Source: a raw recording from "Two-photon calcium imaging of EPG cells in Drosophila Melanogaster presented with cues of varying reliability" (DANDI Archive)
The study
The authors image EPG neurons, the head-direction (compass) cells of the Drosophila central complex, in head-fixed flies walking on an air-supported ball with a visual stripe and/or wind as direction cues. It asks how cue reliability shapes the head-direction signal and how cues are combined and learned.

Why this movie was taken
It is from the final wind-only block, after stripe and wind were paired. Wind is in closed loop (moves with the fly's own turns). Adult female, fly 43, 60D05/GCaMP7f; brighter means more calcium, a proxy for activity. Two-photon view of the protocerebral bridge, which runs across the frame; each half maps the full circle of directions. Top: fluorescence, mean of 12 planes. Bottom: rise above each pixel's 20th percentile; leftover brain movement also shows. 183 frames, 0 to 59.49 s, about 0.33 s apart, 3 volumes averaged per frame; rigid motion correction, smoothing, fixed contrast. Scale not recorded; the picture may be rotated or mirrored. The clip had the most turning of three random stretches. Ball heading (cumulative degrees): 0 at 0 s, -72 at 3 s, -77 at 27 s, -222 at 30 s, -253 at 31.5 s, -190 at 36 s, -215 from 49.5 to 55.5 s, -230 at 58.5 s.

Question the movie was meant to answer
Where along the bridge is EPG activity over time, and how does it relate to the fly's turning when wind is the only cue?

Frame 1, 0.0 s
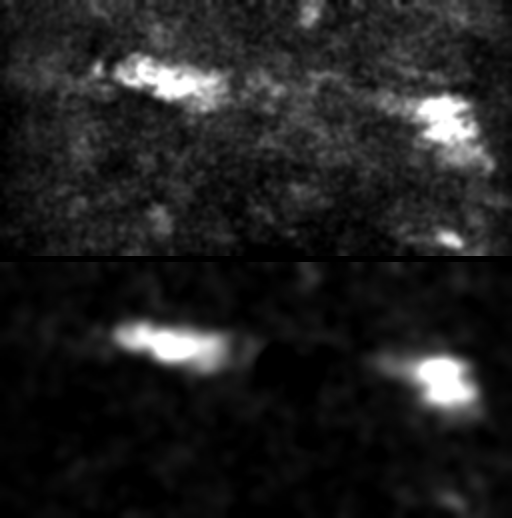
EPG neurons hold the fly's sense of heading as a local peak of activity. Each neuron has its dendrites in one wedge of the ellipsoid body and sends an axon to a single glomerulus of the protocerebral bridge, so one bump in the ring appears as two bumps here, one in each half. In other work, broad inhibition keeps a single bump alive, PEN neurons push it around as the fly turns, and ring neurons carrying visual or wind signals anchor it to the outside world through plastic inhibitory synapses onto EPG cells. With the stripe gone, this block tests how well wind and self-motion together keep the bump tied to heading after the two cues were paired.

At the start, the compass is already in an organized state. GCaMP7f reports high calcium in a stretch midway along one half and in a more compact group of glomeruli toward the outer end of the other, while the bridge between them, including near the midline, stays dim. The two peaks are not mirror images; they lie about half a bridge apart, as expected if both represent the same direction in repeated maps. A single frame cannot say which heading this is, or whether wind is anchoring it; that needs the coming turns.

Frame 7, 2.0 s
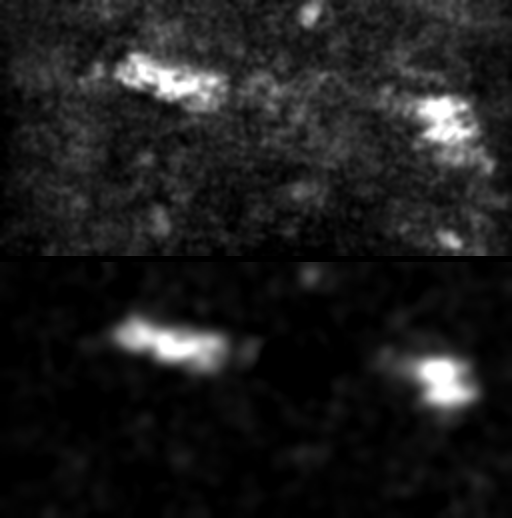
The EPG population is holding its heading estimate in place while its activity weakens a little. Both bridge peaks stay in the same glomeruli for the full two seconds, but GCaMP7f falls modestly and gradually in both halves, and the shoulders of the outer peak fade most clearly. The EPG cells of the two halves share one heading, so a joint decline without a shift could mean weaker drive to the bump. In other work, bump intensity in the bridge rises with turning speed (PMC5440168), so a slowly turning fly would fit. A small focus change fits about as well, because a bright off-bridge spot also dims, by about a quarter.

The ball reads only -10 degrees at 1.5 s and -72 at 3 s, so most of that turn lies after this point. Ten degrees is less than a quarter of the 45-degree spacing between glomeruli in one half, too little to expect a clear step. The still bump therefore agrees with the fly rather than failing to follow it, but it cannot show whether wind or the ring's own persistence holds it there.

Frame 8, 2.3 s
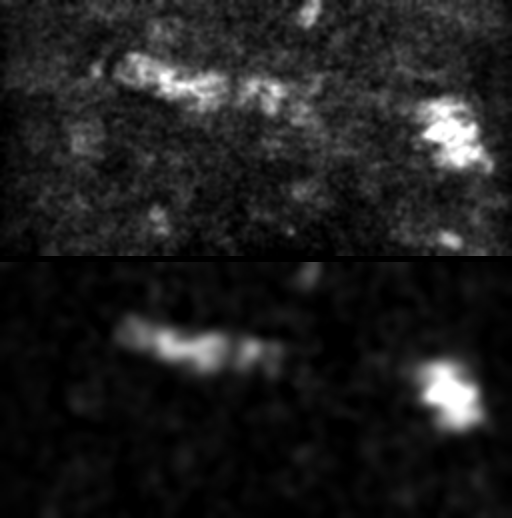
The compass has begun to move: EPG activity is shifting in the same direction along both halves of the bridge. In one half, GCaMP7f falls in the outermost active glomeruli while a previously faint group closer to the midline switches on. In the other half, the peak extends outward into the end glomeruli as its midline-facing shoulder fades. One peak moves toward the midline and the other away from it, as expected when repeated maps report a single rotation. The small bright spots off the bridge do not share this shift, which argues against brain movement.

This fits the fly being partway through its 72-degree turn by 3 s, making a failure to follow less likely. PEN neurons are probably exciting EPG cells on the leading side, while inhibition suppresses the trailing side. GCaMP7f decays slowly, so the older glomeruli may still glow after firing drops and make the bump look broader. Self-motion and wind change together here, so either could be driving the shift.

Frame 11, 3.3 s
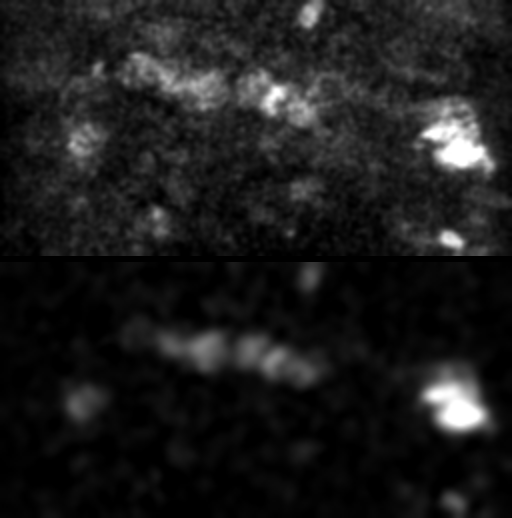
The EPG bump finishes most of its shift by about 2.6 s and then nearly stops at its new heading. Activity spreads toward and perhaps across the midline, while the outer peak settles in the end glomeruli of its half. After 2.6 s these positions barely change, and the abandoned glomeruli keep fading. That slow tail fits GCaMP7f decay and continuing inhibition of the trailing EPG cells better than continued rotation.

A third patch switches on beside the opposite outer end of the bridge, about as far from the near-midline activity as that activity is from the outer peak. It is probably the end glomerulus of that half, where the repeated map wraps around, so a third peak need not mean a second heading. Its appearance in step with the shift supports this, though an off-bridge process cannot be excluded.

The settling matches the ball, which is at -72 degrees by 3 s. Self-motion and wind remain inseparable.

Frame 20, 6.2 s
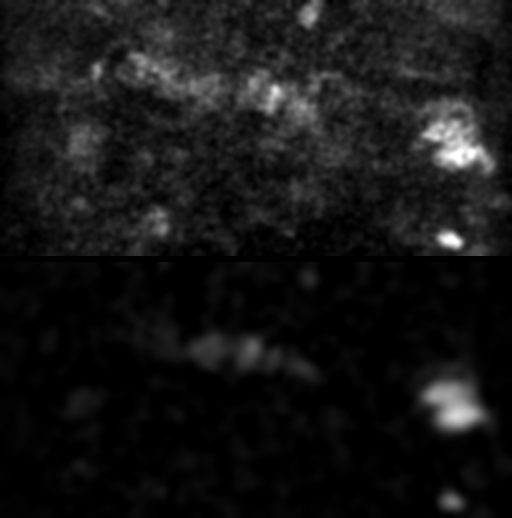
The compass now holds its new heading while its activity winds down. The near-midline and outer EPG peaks stay in the same glomeruli from 3.3 to 6.2 s, but GCaMP7f falls in both. The outer peak dips sharply for about a third of a second, partly recovers by 4.9 s and then declines gradually. A decline lasting about three seconds is probably too slow to be indicator decay alone, so EPG firing itself is likely easing as turn-related drive subsides. The ball stays between -71 and -73 degrees from 3 to 6 s, so the fly has indeed stopped turning.

The small patch beyond the opposite end fades nearly to background along with the peaks, strengthening its reading as the wrapped-around end glomerulus. One bright off-bridge spot does not dim, which argues against general bleaching, although another dims by about a fifth, so a small focus change remains possible.

Recurrent excitation could hold the weakened bump in place, as could steady wind input; stillness cannot separate them.

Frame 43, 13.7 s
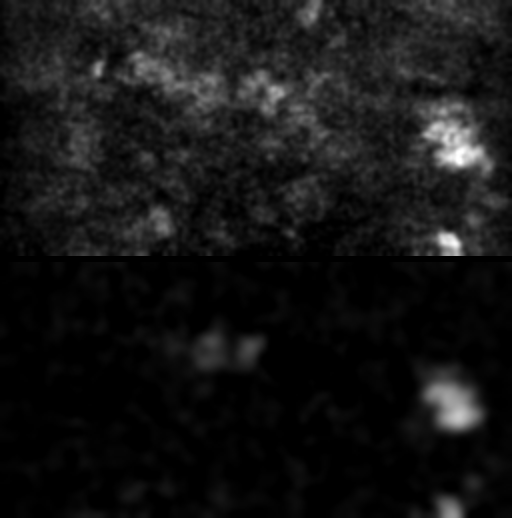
The compass keeps the same heading for another seven seconds while its activity settles to a weaker, narrower bump. The outer EPG peak stays in its end glomeruli and dims only modestly. The near-midline activity shrinks, mostly by about 8 s, as GCaMP7f fades in the flank reaching toward the outer peak, leaving two weak neighbouring glomeruli. The wrapped-around patch at the opposite end also disappears. These losses lie on the side that led the earlier turn, but the outer peak makes no matching step back, so they probably reflect weak flanks falling below inhibition or detection rather than a reverse rotation. The changing brightness balance within the outer peak is only flicker.

The ball's net change of about 5 degrees from 3 to 27 s fits this stability. Recurrent excitation with broad inhibition could hold the bump at low drive, and closed-loop wind would also be nearly constant if the fly is still, so the wind's contribution remains untested.

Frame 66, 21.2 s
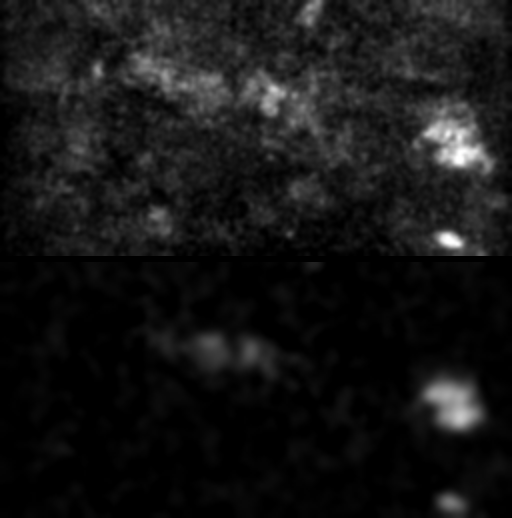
The compass has reached a steady plateau: for another 7.5 s the EPG population keeps the same heading, and its earlier decline has essentially stopped. The outer peak stays in its end glomeruli and the weaker pair near the midline stays put, with no joint shift in the two halves. Brightness changes within either peak are no larger than frame-to-frame flicker.

GCaMP7f signal left over from the turn would have gone by now, so these EPG cells must still be firing. Recurrent excitation balanced by broad inhibition could sustain a bump at this level, as could steady wind input. The lasting difference in strength between the halves probably reflects labelling, depth or how the glomeruli sit in the imaged planes, since both report one heading.

The plateau agrees with the ball's small net change from 3 to 27 s, but without a turn it cannot show what wind contributes.

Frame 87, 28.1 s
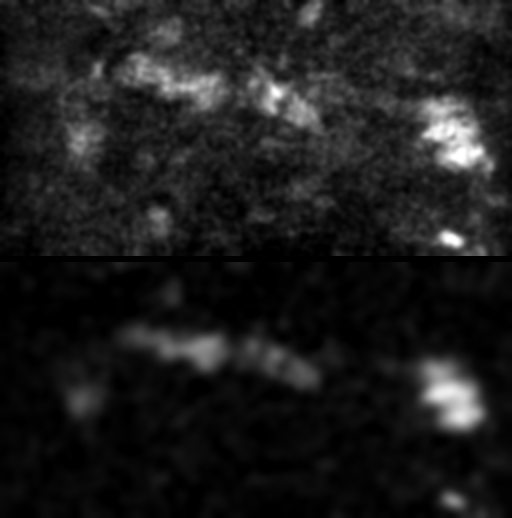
The compass is waking up: EPG activity rises and broadens in both halves of the bridge as the next turn approaches. The plateau lasts until about 25.8 s. The outer edge of the outer peak brightens by 26.8 s, and by 28.1 s GCaMP7f has risen across both peaks, to nearly three times the plateau level overall. The near-midline activity spreads in both directions, the outer peak gains a shoulder facing the midline, and the wrapped-around end patch returns with them. The brightest off-bridge spot hardly changes, which argues against a focus change.

Flanks are growing on both sides while the old peaks persist, so this is mainly a gain in amplitude and width, not yet a clear rotation. The ball still reads -77 degrees at 27 s, when the gain is already under way, and -116 at 28.5 s. The drive therefore rises before any net turn shows on the ball. Forward walking or small balanced leg movements could supply it, probably lifting weak flanks above inhibition or detection, and PEN neurons may pass it on. Changing wind is a less likely first cause, since closed-loop wind moves only when the fly turns, although tiny turns between readings would be missed.

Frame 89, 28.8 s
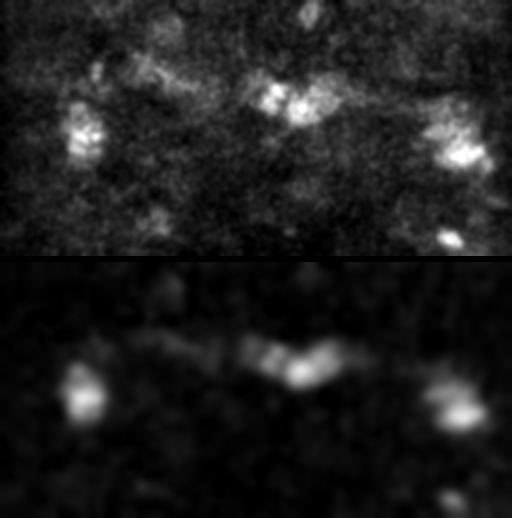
The compass is now rotating: after about 0.3 s with little change, the EPG bump jumps along the bridge between 28.4 and 28.8 s. GCaMP7f drops in the stretch leading up to the midline and rises in glomeruli at and just past it. In the other half, the outer peak loses its midline-facing side and keeps its end glomeruli. The bright off-bridge spot stays put, so this is not brain movement.

The patch at the opposite end brightens to rival the main peaks just as that half's activity runs out at the midline. This strongly supports its being the wrapped-around end glomerulus; the new activity past the midline is probably the same wrap in the other half.

The shift has the same direction as the first, and the ball turns the same way both times (-77 to -222 degrees between 27 and 30 s). PEN drive probably recruits the leading EPG cells while inhibition silences the trailing ones. Closed-loop wind changes too, so its share remains unknown.

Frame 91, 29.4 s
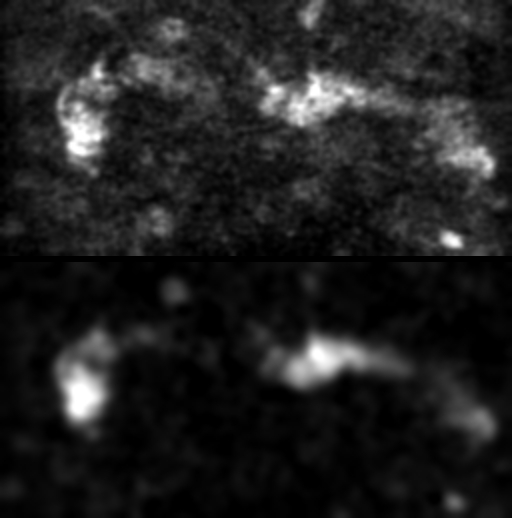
The compass keeps rotating, and the EPG bump is now completing its wrap in both halves of the bridge. In one half, the end glomerulus brightens strongly by 29.1 s, and by 29.4 s activity has spread into its neighbours toward the midline, while the old stretch just before the midline fades. In the other half, the outer peak dims progressively, and the activity at the midline extends outward along the bridge. The matched handover, with both halves shifting the same way, is what a ring laid out as two repeated maps should do, and it confirms the end patch as part of the compass.

The shift progresses over successive frames, so the earlier "jump" looks more like one step of a fast, continuous rotation. It falls within the ball's turn from -77 to -222 degrees. The trailing glomeruli still glow, probably through slow GCaMP7f decay, so the bump looks broader than the firing. PEN drive and changing wind remain inseparable.

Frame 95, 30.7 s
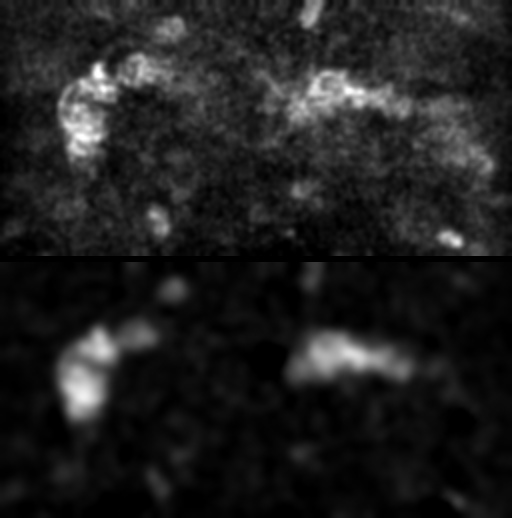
The compass completes its handover and then slows, leaving one clear EPG bump in each half of the bridge. The old outer peak drops sharply by 29.7 s and is nearly at baseline by 30.1 s, while activity closest to the midline also fades. On the leading side, the bump spreads outward in that half and, in the other half, from the end glomerulus into neighbours nearer the midline. Most of this happens by 29.7 s. After that, the weight drifts only slightly the same way in both halves; a brief weakening of both leading flanks at 30.4 s is within flicker.

The quick loss of the old peak supports the earlier view that its glow was mostly GCaMP7f decay after inhibition silenced those cells. The slowing fits the ball, which turns 145 degrees from 27 to 30 s but only 31 degrees over the next 1.5 s. Weaker PEN drive probably explains it, though the wind's motion slows too, so the cues remain inseparable.

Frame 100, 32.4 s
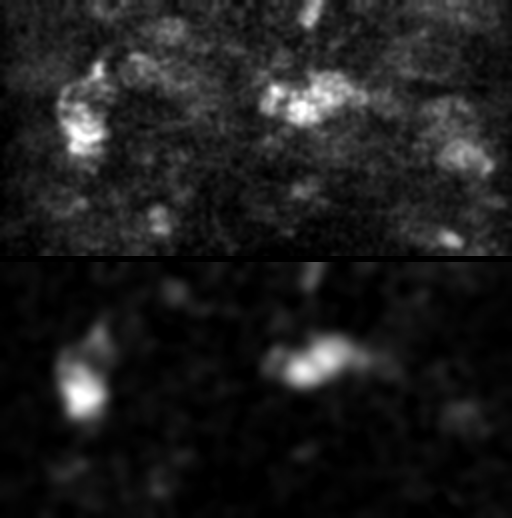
The compass takes one last step forward, then reverses, the first clear backward rotation in this movie. By 31.1 s EPG activity has moved onto the leading flanks, toward the midline in one half and outward in the other, and it stays there at 31.4 s. From 31.7 s both bumps retreat together. One returns to its end glomerulus as its inner neighbours fade, while the other draws back to the midline and slightly across it. By 32.4 s the old outer peak begins to relight faintly, as the repeated maps predict for a bump nearing the wrap.

The ball stands at -253 degrees at 31.5 s and reads -213 at 33 s, so the fly turns back over the same stretch and the compass turns back with it. The bump moves back by about 60 degrees, somewhat more than the 40 degrees between those two readings. The opposite-side PEN population probably now drives EPG cells on the former trailing side, while inhibition silences the flank just reached. Closed-loop wind reverses too, so its contribution remains unresolved.

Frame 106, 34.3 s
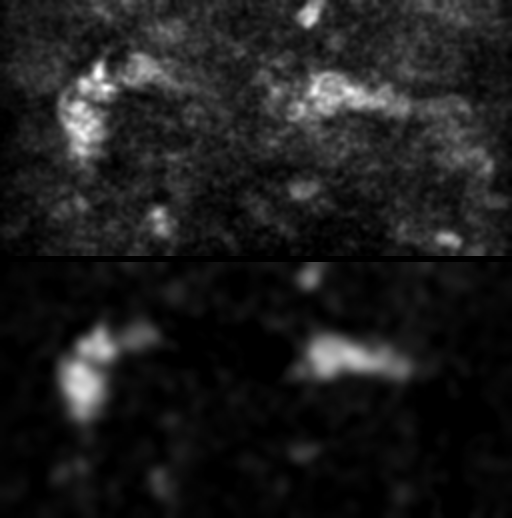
The compass finishes backing up and then rotates forward again, following the fly. The EPG bump retreats a little further until 32.7 s, when the old outer peak and activity across the midline are at their clearest. From 33.0 s it creeps forward: the old outer peak fades, the activity across the midline disappears by 34.0 s, and the midline bump slides outward. The other half catches up mainly at 34.3 s, when EPG cells next to the end glomerulus switch on toward the midline. The two halves thus end up shifted the same way, with the leading flanks broad and less intense, as expected when slow GCaMP7f decay overlaps a moving bump.

The ball reads -213 degrees at 33 s and -245 at 34.5 s, so the fly turns forward again at the same time and in the same direction. The bump covers about 55 degrees from 33.0 to 34.3 s against about 32 on the ball. Those readings are too sparse to show whether it overshoots or only tracks faster turns between them. PEN drive has probably switched back to the first side. No drift or wind correction is needed to explain the step.

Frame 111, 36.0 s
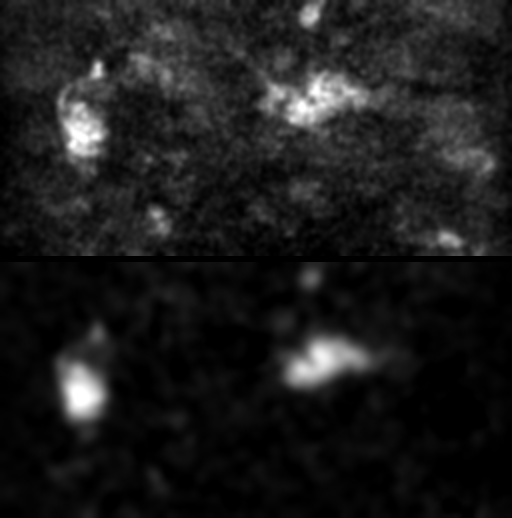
The compass reverses again, in clear agreement with the ball. EPG activity first reaches a little further forward at 34.6 s, then both bumps retreat together, mostly between 34.6 and 35.6 s. In one half, the glomeruli nearer the midline go dark while the end glomerulus brightens. In the other, the outward flank fades and activity grows at and just across the midline. By 35.6 s the positions have nearly settled, leaving a narrower, stronger bump.

The ball goes from -245 degrees at 34.5 s to -190 at 36 s, a backward turn of 55 degrees, and the bump moves back by about 50. The opposite-side PEN cells probably drive this step, with inhibition clearing the abandoned flank. The bump now resembles its place partway through the earlier turn from -77 to -222 degrees, which fits a heading of -190. The fly therefore turned back, forward and back again within five seconds, and its compass followed each swing and kept its calibration. Closed-loop wind swings with the fly, so it may help, but its share cannot be read from this.

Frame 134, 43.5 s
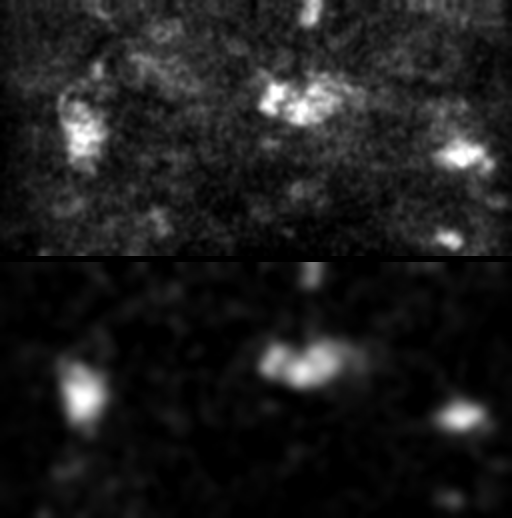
The compass keeps roughly the same heading for about six seconds, with small backward swings, then takes a larger one. The EPG bump stays mainly in the end glomerulus of one half and at the midline of the other. Around 36.9 s and again around 40.2-40.5 s, activity just across the midline strengthens, the old outer peak relights and the outward flank dims. Both halves shift together each time and return within about a second, so these are small real rotations of about 20 to 25 degrees, not edge flicker. The bump also stays strong, as expected of a fly that keeps moving: the ball wavers between -189 and -205 degrees.

From 42.2 s the same pattern builds, and by 43.1 s the old outer peak has switched on brightly, reaching its strongest at 43.5 s. Activity thus returns at both wrap points, as expected for one bump straddling the seam of the repeated maps. Off-bridge spots change far less, so brain or focus movement is unlikely to explain it.

The ball goes from -205 degrees at 42 s to -190 at 43.5 s, so the fly turns backward as the bump does. The bump moves about 40 degrees against 15 on the ball, which may reflect turning between readings or imprecision at the seam. PEN drive is probably recruiting EPG cells on this side, and wind changes with it.

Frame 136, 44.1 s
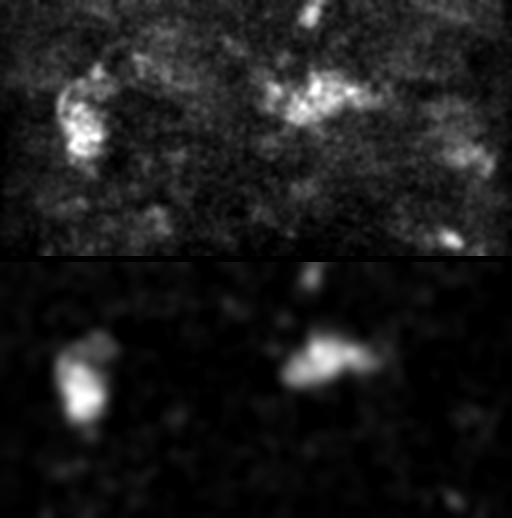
The compass reverses once more, and EPG activity rotates forward, undoing the backward step within about 0.6 s. Most of the switch is over by 43.8 s: the old outer peak collapses, activity just across the midline weakens, and the midline bump extends outward. In the opposite half, the end glomerulus stays bright and a faint flank appears on its midline-facing side, slightly clearer by 44.1 s. Both halves therefore shift the same way again, while the off-bridge spot near the vanished peak persists, arguing against focus loss.

So steep a fall means those EPG cells probably stopped firing abruptly, through renewed inhibition, as PEN drive favoured the other side. The ball goes from -190 degrees at 43.5 s to -217 at 45 s, so the fly turns forward over the same stretch. The backward excursion was a brief real turn and return, and it left no obvious lasting offset. Compass drift corrected by wind is not needed to explain it, although the wind moved with the fly throughout.

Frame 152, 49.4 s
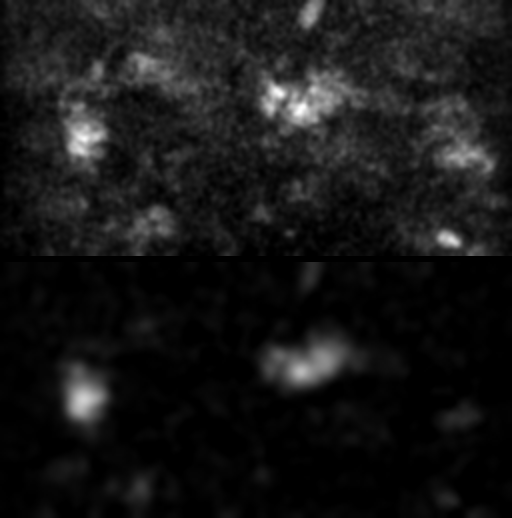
The compass wavers with the fly, then settles slightly backward as its activity winds down. After a last small step forward by 45.1 s, EPG activity reappears just across the midline and in the old outer peak by 45.8 s, while the end glomerulus loses its flank toward the midline. By 46.7 s this mostly reverses, and by 47.4 s the backward arrangement returns and stays, though fainter. The ball makes a small backward swing over this stretch, from -217 degrees at 45 s to -205 at 46.5 s, before reaching -213 at 48 s. An off-bridge spot shifts between about 45 and 48 s, so some brain movement is mixed in, but the matched changes at both wrap points favour a real wobble.

From 46.7 s GCaMP7f falls gradually in both main peaks, by about a third, as it did after the first turn. One off-bridge spot dims by only about half as much, so a focus change can explain part of the fall and easing movement-related drive probably the rest. The ball's steady -213 to -215 degrees fits a fly that has stopped.

The bump rests about 30 degrees short of the ball, whereas the two agreed at 45 s. That is less than one glomerulus, too little to establish compass drift.

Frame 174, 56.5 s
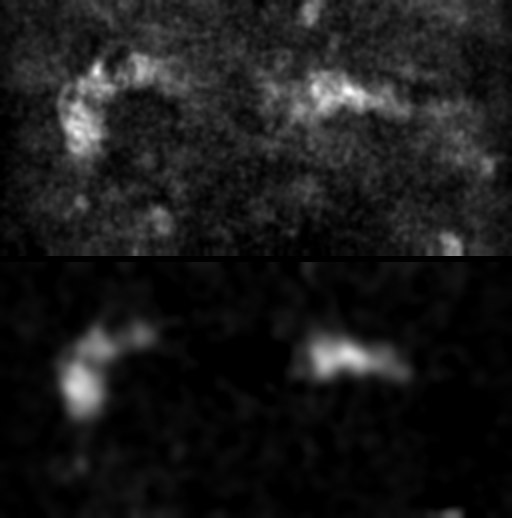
The compass holds one heading for about six seconds while the fly stands still, then steps forward as activity picks up. From 49.4 to 55.2 s both EPG peaks stay in place, matching a ball reading of -215 degrees from 49.5 to 55.5 s. The faint old outer peak is gone by about 51 s and activity just across the midline weakens, probably as low drive lets inhibition trim the bump's trailing edge. This moves the centre of activity forward by about 15 degrees without any turn.

Both peaks brighten from about 55.6 s. By 56.5 s EPG cells next to the end glomerulus switch on toward the midline, while the other half's bump extends outward and leaves the midline. An off-bridge spot has been displaced since about 53.3 s, showing some brain movement, but it is unchanged between 55.2 and 56.5 s, so movement does not explain this paired shift.

PEN drive is probably recruiting the leading cells. The ball reads -215 degrees at 55.5 s and -204 at 57 s, a small net change the other way. The forward step of about 35 degrees therefore has no match in the readings: the fly may have swung forward and back between them, or the compass may have briefly run ahead. Changing wind remains inseparable.

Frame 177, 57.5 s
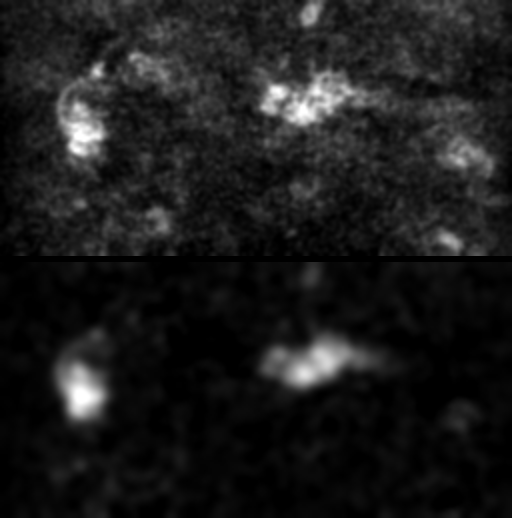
The compass reverses again, and EPG activity rotates backward, undoing the forward step within about a second. The quickest change comes by 56.9 s: the farther of the newly active glomeruli on the midline-facing side of the end glomerulus goes nearly dark, while in the other half the outward flank fades and activity grows at the midline. The rest is slower. By 57.5 s the end glomerulus stands almost alone, activity has spread just across the midline, and the old outer peak begins to relight faintly. An off-bridge spot shifts as the step begins, so that faint patch is uncertain, but brain movement would not explain the matched shift in both halves.

PEN drive has probably switched sides, with inhibition clearing the abandoned flank; slow GCaMP7f decay may account for its lingering glow. The ball reads -204 degrees at 57 s, 11 degrees back from its resting -215, so the end of this backward step agrees with a fly that has turned slightly back. It does not show whether the forward step before it was a real turn, because both steps fit between two readings. A quick turn and return, or an overshoot corrected by wind, would both fit.

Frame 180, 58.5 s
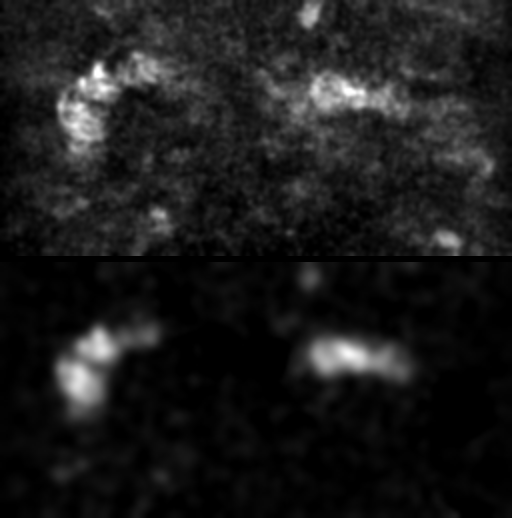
The compass rotates forward once more, reversing the backward step just described. For the first 0.3 s the EPG bump stays put, and the old outer peak brightens slightly, making it more likely that its relighting was real. By 58.2 s that peak is gone and cells next to the end glomerulus switch on toward the midline. By 58.5 s these rival the end glomerulus and a farther group joins, while the other half's bump leaves the far side of the midline and extends outward. Off-bridge spots barely move, so this is rotation, probably PEN-driven with inhibition clearing the trailing side.

The ball goes from -204 degrees at 57 s to -230 at 58.5 s, so this time the fly is turning in the same direction as the bump. The bump covers about 60 degrees, more than one glomerulus, against 26 between readings. Part of that could be a further backward swing of the fly after 57 s that the readings miss. Part could be the compass catching up, since it sat short of the ball during the preceding rest. Wind turns with the fly, so it could help with such a correction, but nothing here isolates it.

